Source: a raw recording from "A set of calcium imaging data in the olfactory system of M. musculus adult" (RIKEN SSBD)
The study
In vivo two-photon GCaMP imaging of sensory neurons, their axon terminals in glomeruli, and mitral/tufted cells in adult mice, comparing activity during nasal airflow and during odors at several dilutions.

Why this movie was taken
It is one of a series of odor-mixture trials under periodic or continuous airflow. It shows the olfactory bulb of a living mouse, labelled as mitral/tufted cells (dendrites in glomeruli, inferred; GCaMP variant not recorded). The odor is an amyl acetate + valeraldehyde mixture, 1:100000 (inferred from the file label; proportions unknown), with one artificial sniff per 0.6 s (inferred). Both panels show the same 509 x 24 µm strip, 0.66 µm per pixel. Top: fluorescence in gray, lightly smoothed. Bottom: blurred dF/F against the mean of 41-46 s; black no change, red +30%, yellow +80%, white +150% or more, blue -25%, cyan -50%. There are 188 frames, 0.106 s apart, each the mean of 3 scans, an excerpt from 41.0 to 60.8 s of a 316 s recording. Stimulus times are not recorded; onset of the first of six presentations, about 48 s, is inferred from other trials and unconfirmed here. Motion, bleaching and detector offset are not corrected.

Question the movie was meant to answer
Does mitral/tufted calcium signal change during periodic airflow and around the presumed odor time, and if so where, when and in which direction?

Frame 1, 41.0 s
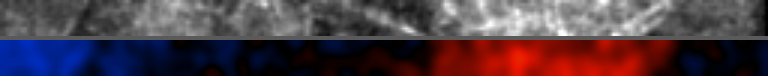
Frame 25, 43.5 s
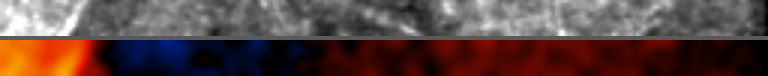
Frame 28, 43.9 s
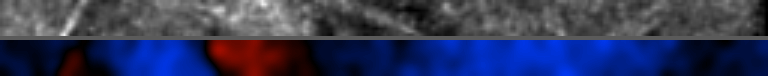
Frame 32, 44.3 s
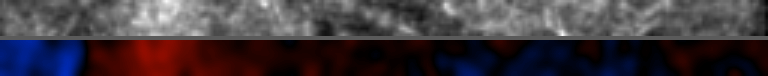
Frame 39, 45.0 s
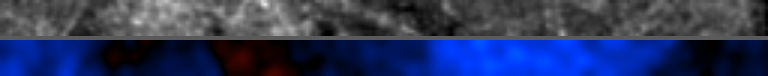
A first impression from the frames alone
Two large odor-like pulses arrive about 5 s before the presumed odor time. Frames: the end territory goes from about 5% below its mean to about 60% above at 42.9 s, clears, reaches about 50% again at 43.5 s and ends by 43.9 s. Nothing similar follows, including at 48 s. Notes: two other trials of this odor pair give the same double pulse there at about 48.8-50.0 s, one of them under continuous airflow. Inference: this is the odor response, the assumed stimulus time is wrong for this trial, and the 41-46 s reference contains the response. Pulsing without periodic sniffs suggests pulsed odor delivery or a circuit rhythm, not sniffing alone.

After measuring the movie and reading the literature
Odor response comes six seconds early, as double pulse
In all three recordings of one strip of a mouse's smell centre, the same patch flashes twice within about a second, but in this one about six seconds earlier than in the other two, so the assumed odor time is probably wrong here; no odor-free recording or valve log was available to prove it.

The tests that would prove the cause could not be run: there is no valve log, no odor-free trial and no access to the other five presentations. What follows separates what is seen from what is inferred.

Seen. The left end territory of the strip flashes twice, at 42.89 and 43.49 s, to about 2.9 and 2.65 times its median. Both peaks and the dip appear in 24 of 24 sub-regions. Up to 21.5% of its pixels are clipped at the peaks, so heights are approximate, but never-clipped pixels show the same double pulse. It is quiet at the presumed odor time, at most 1.15. The observation is confirmed; the reader's 60% is low, because the reference window contains the event.

The same double pulse occurs once in 3 of 3 movies, but at 48.80 and 48.78 s in the other two, with shape correlations of 0.989 and 0.935. In both periodic trials the neighbouring territory's two lowest sniff peaks of 33 fall in the event. The continuous trial lacks this suppression, and its strip registers less well (r = 0.77).

Inferred. This is probably the odor response, about 6.1 s earlier than in the other two recordings. A late recording start is the simplest reason but is untested. Equal sniff phase in 2 of 2 periodic trials (0.700, 0.711) shows locking to the sniff, which a spontaneous event could share. A template of all regions but the flashing one failed to pick out the event.

Processing. Averaging three scans gives 0.106 s sampling, enough to separate peaks 0.6 s apart but not to compare 0.605 with 0.65 s. Smoothing acts in space and cannot make two peaks. The 19.8 s excerpt hides everything before 41.0 s, only 1.7 s before the event, so earlier events cannot be excluded, nor can it be said which presentation this is.

Double pulse without sniffs. The one continuous trial has no 1.67 Hz component outside the event, while the measure finds it in both periodic trials. Pulsed odor is the economical reading, since mitral and tufted cells follow odor pulses under near-constant airflow (PMC9145232) and the record says odor may be pulsed. A circuit rhythm or an on-off response is not excluded.

Known. Sniff-linked responses and suppression are described in PMC6597857. The likely source, Iwata et al. 2017, was unreadable. What remains is a practical correction for this one file: averages aligned at 48 s or referenced to 41-46 s would misread it.

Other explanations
(1) Spontaneous paired burst of G1, not odor: about 8%. It fits sniff locking, but would need the shape seen in two other trials and a failure of odor at 48 s. (2) Odor reaching the nose at an unplanned time (accidental valve opening, residue in the line): about 5%; not separable without logs. (3) Motion, focus, display or excerpting artefact: under 2%; clipping distorts peak heights but does not make the two peaks. For the continuous trial's two peaks: (4) circuit rhythm started by odor onset, about 25%. For: no 1.67 Hz component outside the event in any region (G1 0.007 against spectral median 0.008, while the same measure gives 0.21 in both periodic trials; fit R2 at most 0.03) and interval slightly longer (0.64-0.65 against 0.605-0.62 s). Against: one trial, one interval, 0.106 s sampling. (5) On and off responses to one odor pulse, about 15%; second peak about 0.85 s after onset.

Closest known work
Nearest opened: PMC6597857, artificial inhalation with two-photon imaging of mitral/tufted cells; odor responses linked to each inhalation, some suppressed, suppression said to be commoner at 2 Hz. Same: a transient per sniff and suppression of ongoing activity. Differs: 0.25 Hz, no continuous flow. PMC9145232 (opened): mitral/tufted cells follow odor pulses at 2-20 Hz with airflow nearly constant; electrophysiology, freely breathing. PMC3027679 (opened): in rats continuous odor-free flow gives no slow rhythm, periodic flow does; field potentials. PMC8127944 (opened): glomerular output calcium follows odor plumes. PMC7378796 (opened): sniff-locking. PMC3610170 (opened): sniff-triggered glomerular output signals. PMC13330860 (opened): human bulb theta; a lead for rival 4. PMC11908152 and PMC6367436: search abstracts only, inhibition between glomeruli. Left as new: only the timing correction for this file; no new biology shown.

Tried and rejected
Motion as cause: rejected. Clipping as cause of the double peak: rejected with never-clipped pixels, but it limits amplitude claims. Templates: G2 alone finds the event here (42.67 s, r = 0.93; next unrelated 0.78) but not in the continuous trial; all regions but G1 does not pick out the event. G3 rise: not specific. Residual 1.67 Hz sniffing in the continuous trial: rejected by a check, which does find it in both periodic trials; other airflow fluctuations cannot be excluded. Interval difference: not resolvable; the spread over sub-regions describes pixels, not trials.

